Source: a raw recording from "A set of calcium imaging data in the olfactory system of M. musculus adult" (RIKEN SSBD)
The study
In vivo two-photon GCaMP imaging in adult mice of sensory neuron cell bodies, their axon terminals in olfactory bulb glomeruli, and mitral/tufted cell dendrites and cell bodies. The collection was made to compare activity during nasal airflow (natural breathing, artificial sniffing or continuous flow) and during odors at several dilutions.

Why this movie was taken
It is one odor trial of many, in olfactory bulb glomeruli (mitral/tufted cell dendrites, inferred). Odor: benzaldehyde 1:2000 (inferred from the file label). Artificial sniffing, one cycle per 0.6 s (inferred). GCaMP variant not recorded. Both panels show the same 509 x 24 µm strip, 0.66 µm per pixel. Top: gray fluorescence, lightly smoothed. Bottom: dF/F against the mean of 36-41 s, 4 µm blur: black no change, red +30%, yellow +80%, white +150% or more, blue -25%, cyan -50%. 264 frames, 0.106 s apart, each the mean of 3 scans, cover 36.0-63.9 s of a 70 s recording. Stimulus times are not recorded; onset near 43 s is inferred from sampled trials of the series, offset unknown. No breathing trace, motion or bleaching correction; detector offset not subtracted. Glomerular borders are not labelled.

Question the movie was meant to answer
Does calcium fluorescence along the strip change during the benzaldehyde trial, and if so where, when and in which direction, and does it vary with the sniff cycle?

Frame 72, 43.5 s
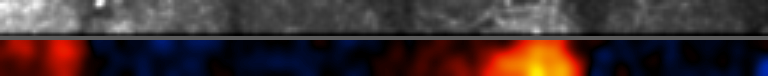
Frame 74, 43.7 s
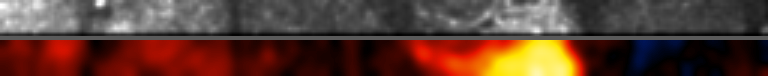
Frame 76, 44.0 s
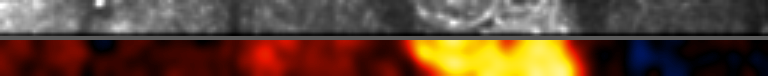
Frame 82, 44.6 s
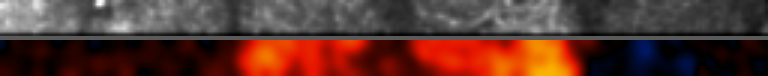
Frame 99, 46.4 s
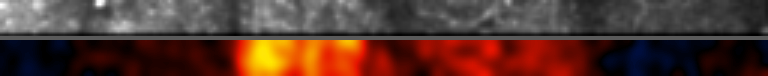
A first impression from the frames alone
Benzaldehyde splits the sniff phase of tuft groups that rippled together before odor. Before odor the core and the dim stretch rippled weakly in phase with the airflow-driven tufts. During odor the core crests about 0.12 s earlier than the airflow-driven stretch and the late-recruited tufts 0.14-0.18 s later, so the two are nearly in antiphase for many sniffs while the reference keeps its rhythm. Glomeruli in one strip could thus carry odor identity by opposite displacement from a shared airflow phase. Differing receptor latency, inhibition at one phase, or slower calcium kinetics in the late group could each cause it. A kinetic lag cannot explain the core's advance by itself. Timing comes from my earlier notes at 0.106 s sampling; the cause is inference.

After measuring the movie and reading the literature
Odor splits glomerular sniff timing into early and late
In one recording, two patches of a mouse's olfactory bulb that brightened together with each sniff of air moved apart during a benzaldehyde smell in all 18 sniffs measured, one peaking about 0.1 s earlier and the other about 0.15 s later than an unchanged neighbour, and this did not happen in the one airflow-only recording of the same strip.

What could not be tested comes first: there is one odor trial, one strip, no sniff or valve trace, no second odor and no sensory-terminal recording. The timing shift is seen; its cause and any odor-identity code are not tested.

With each artificial sniff, airflow alone makes some bulb glomeruli brighten and dim. One stretch of this strip does so strongly (about 11%) at a steady 0.6 s period. Before odor, the neighbouring dim stretch and the right part of the core ripple weakly at almost the same moment, +1 and +39 ms on average.

During benzaldehyde that shared timing breaks. In 18 of 18 sniffs the late-recruited stretch crests more than 60 ms after the reference and the right core more than 60 ms before it; before odor this happens in 0 of 11 sniffs. Window averages are +130 to +192 ms and -96 to -111 ms, against at most 29 ms for an in-phase ripple with matched noise. The two lie 147-157 degrees apart. All 40 late columns and all 22 right-core columns agree. Motion, saturation, scan averaging and smoothing cannot make opposite shifts on a common frame clock.

Several measurements narrow the claim. The left core leads by only 20-30 ms, so the core is not one timing unit. A whole-span null was too noisy for the right core. Growth of the late lag through the trial is not secure.

The second movie is the useful control. With increased airflow and no odor, 0 of 18 sniffs show the split, although the stretches respond more than before. This argues against inherently slow dendrites or indicator, though slowing at high calcium remains possible. Slow kinetics also cannot make the right core lead.

The best account, inferred, is that odor-driven excitation reaches each glomerulus at its own inhalation-linked latency, shaped by local inhibition, and overrides a weak airflow ripple. The late ripple ends near 55 s while mean calcium stays high, but some irregular ripple returns later, which this account does not predict.

The nearest paper I opened, PMC6597857, reports glomerulus- and odor-specific inhalation latencies with wider diversity in output neurons. What remains beyond it is the opposite displacement from an airflow reference in one strip. The likely source, Iwata and colleagues 2017, 'Mechanosensory-based phase coding of odor identity in the olfactory bulb' (title), could not be opened; its title and this file's figure label suggest the effect is its subject. The finding is real in this trial and very probably already reported.

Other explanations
1. Circuit inhibition at one sniff phase as main cause (about 35%, overlapping the main account). For: PMC6597857 attributes added diversity to feedforward inhibition; PMC7378796 finds early hyperpolarisation in putative tufted cells and phase advance in putative mitral cells. Not separable here.
2. Slower calcium or indicator kinetics in the late group as the whole cause (about 5%). Against: the same tufts follow airflow at +10 to +45 ms; one first-order stage adds under 150 ms, while the late lag exceeds that in two windows (163, 192 ms); it cannot give the right core's lead. Slowing at very high calcium may contribute, because airflow does not raise this stretch as far.
3. Different cell types dominating different stretches (about 10%). Against: the same stretches are roughly in phase before odor and in the airflow trial.
4. Changed airflow when odor is switched in (under 3%). Against: 0 of 18 sniffs in the airflow movie.
5. Motion, light spread, saturation, averaging or frame timing (under 2%). Against: opposite signs on one frame clock, motion at most 0.05 px, dark borders.
6. Odor-identity code: not testable with one odor.

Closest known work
Nearest paper opened: PMC6597857 (passages read). Artificial inhalation with GCaMP6f; glomerulus- and odor-specific inhalation latencies, larger diversity in mitral/tufted cells. Same: inhalation-linked timing that depends on glomerulus and odor. Left over here: displacement in opposite directions from an airflow-driven reference in the same strip, with an airflow-only control.
PMC7378796 (passages read): odor advances putative mitral spikes (268.6 to 206.7 ms), not tufted. Same: odor-evoked advance. Differs: single cells, no opposite shift of neighbouring glomeruli.
PMC8059884 (passages read): attributes much timing diversity to OSN input. Differs: glutamate sensor.
PMC8578712 (passages read): receptor blockade delays glomerular transients by about 255 ms. Differs: pharmacology.
PMC13116878 (passages read): summarises Iwata 2017 on airflow-driven glomeruli; no phase in the passages.
PMC12236928 (opened, no match); PMC3610170 (opened, no match).
Iwata et al. 2017 Neuron: not opened, no PMC id found; probably the same data and phenomenon.

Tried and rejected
Motion, saturation, repeated frames and chance alignment rejected. Drifting reference rejected: it slides about 35 ms and lags are relative to it. Vector mixing with the pre-odor airflow ripple: subtraction keeps or enlarges the late and right-core shifts. General airflow effect: 0 of 18 sniffs. Uniform core rejected. Drift of the late lag not secure. Whole-span null for the right core failed because of the onset transient and was replaced. The left stretch ripples after 58 s with a lead of about 50-100 ms but has no usable ripple during odor, so it was not counted. Averaging: each frame is the mean of 3 scans and the dF/F panel is blurred by 4 um; I used the gray panel, itself lightly smoothed. Averaging shifts all regions equally and lowers amplitude, so it cannot create opposite lags; smoothing could only blend them at borders. Regions were chosen after seeing the kymograph, but every column inside the late and right-core regions agrees. The excerpt (36-63.9 of 70 s) omits earlier baseline.

